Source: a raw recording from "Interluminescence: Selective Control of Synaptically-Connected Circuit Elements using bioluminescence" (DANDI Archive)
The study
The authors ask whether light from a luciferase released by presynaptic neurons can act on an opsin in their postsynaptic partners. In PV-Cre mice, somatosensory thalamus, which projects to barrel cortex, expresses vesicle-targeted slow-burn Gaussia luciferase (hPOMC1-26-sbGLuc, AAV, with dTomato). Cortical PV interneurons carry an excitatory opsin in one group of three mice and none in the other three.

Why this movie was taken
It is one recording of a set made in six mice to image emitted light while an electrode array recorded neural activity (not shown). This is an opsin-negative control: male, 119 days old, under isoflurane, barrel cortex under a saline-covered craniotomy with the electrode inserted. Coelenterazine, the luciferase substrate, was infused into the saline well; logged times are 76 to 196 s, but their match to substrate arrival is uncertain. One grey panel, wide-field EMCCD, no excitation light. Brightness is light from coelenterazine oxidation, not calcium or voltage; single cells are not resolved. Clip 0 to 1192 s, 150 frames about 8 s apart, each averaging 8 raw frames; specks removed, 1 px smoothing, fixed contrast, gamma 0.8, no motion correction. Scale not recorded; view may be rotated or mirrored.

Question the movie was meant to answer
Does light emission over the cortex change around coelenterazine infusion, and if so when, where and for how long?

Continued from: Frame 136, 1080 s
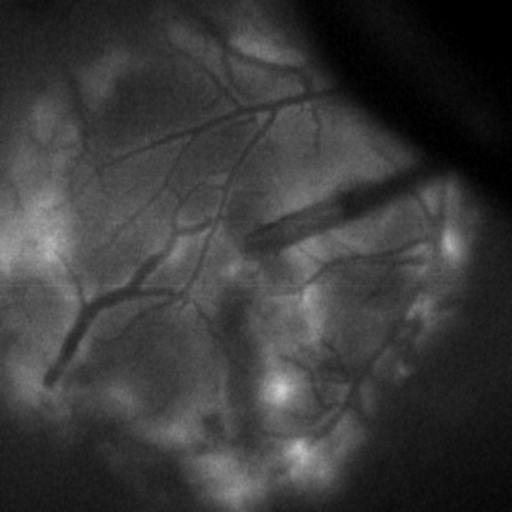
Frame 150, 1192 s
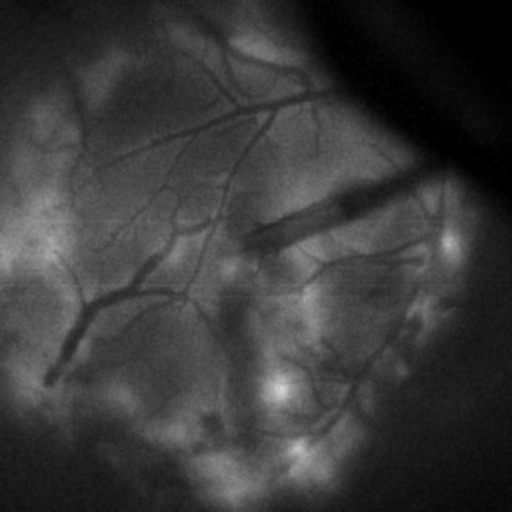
The system stays near its plateau to the end of the recording, with slow local trends rather than a steady level. Over 112 s the isolated spot gains about 4% and the cortex below the vessel about 5%, while the far-margin patch loses about 8% and the outer paired patch about 10%, more than neighbouring moments differ. Surface vessels keep their courses and widths. Weak, lasting oxidation of coelenterazine in the tissue fits this better than stray light alone; whether sbGLuc drives it is open, because the fluid surface changed and left no matching pre-infusion baseline.

Across the movie, a glow present before the infusion was fading, then emission rose clearly within about 30 s of the logged start, peaked near its end, and lost half of its excess by about 330 s. Moving fronts and the veiling of vessels point to light in the surface fluid at first, from non-enzymatic oxidation or released and leaked sbGLuc. What remained was fixed to the tissue, and between 232 s and the end the main vessel's shadow more than doubled without widening, so light from beneath may have grown as the fluid cleared. Thalamic terminals never gave a broad, separable delayed signal. Deep, scattered output could be missed, so this doesn't show that they failed to emit.

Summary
Thalamic axons in this cortex should carry sbGLuc in their synaptic vesicles. The enzyme needs coelenterazine and oxygen to make light, and release should expose it to substrate. The cortical PV cells carry no opsin, so any light has no engineered receiver. Before the logged infusion (76 s) a dim glow was already present and fading, by about a fifth in 72 s; companion mice were nearly dark at this stage, so leftover or early coelenterazine is more likely than stray light alone. From 80 to 88 s arriving fluid altered the surface optics. From 96 to 104 s light rose clearly, and until about 168 s it swept across the cortex in moving fronts that paled the vessels. It saturated the display at the far margin from about 184 to 216 s, the whole field peaking near 192 s, just before the logged end (196 s). The diffuse glow then decayed over about 3 minutes per e-fold, approaching a plateau by about 776 s. Fluid-borne coelenterazine, oxidizing without enzyme or meeting released or leaked sbGLuc, best explains the fronts. As the veil cleared, haemoglobin-dark surface vessels emerged, along with fixed bright patches that outlasted the fluid glow. No broad, delayed signal separable as terminal output appeared, but a few places brightened slowly.

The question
Partly answered. Light over the cortex did change around the logged infusion: clearly up from about 96 s, strongest near 192 s, half of its excess lost by about 330 s, and near a plateau by 776 to 928 s, still above the level just before infusion. It began beside the electrode shaft and around the exposed margins, spread over the vessel (128 to 144 s), then peaked at the far margin. The 0, 128, 232, 472 and 1192 s frames show the rise and decline. The movie does not identify the source. Fluid changed the optics at onset, light was already present, substrate arrival is uncertain, no animal lacking luciferase is shown, and cells are unresolved. Without opsin or the electrode recording, it says nothing about postsynaptic effects.

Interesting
1. Fixed patches outlast the diffuse glow. The isolated spot gains roughly a third between 376 and 1192 s while the haze fades, and the outer paired patch falls by nearly a third after 928 s. In companion recordings similar patches appear only after coelenterazine and then persist, so I favour local coelenterazine oxidation over stray light. I am fairly confident of that, not of the enzyme. Test: vehicle infusion, mice lacking sbGLuc, dTomato map and histology.

2. Vessel shadows deepen late. The main vessel removes more than twice as much light at the end as at 232 s, at constant width. More light may be rising from tissue beneath, a possible slow sbGLuc signal, or the fluid may simply scatter less. Confidence in the change is high, in its cause low. Test: reflectance imaging alternated with emission, and a cleared saline surface.

3. Light travels as fronts (104 to 192 s), then fades almost in place. Inflow probably mixes substrate, which is then oxidized or diluted. I am fairly confident of a fluid contribution, but not of its chemistry. Test: coelenterazine in mice lacking sbGLuc, and luciferase assays of sampled saline.

4. A broad, blurred dark band beside the isolated spot deepens by 472 s and persists in place. It could be a deeper vessel, a fold or blood from insertion. Confidence in its identity is low. Test: reflectance imaging at haemoglobin wavelengths, refocusing and histology.

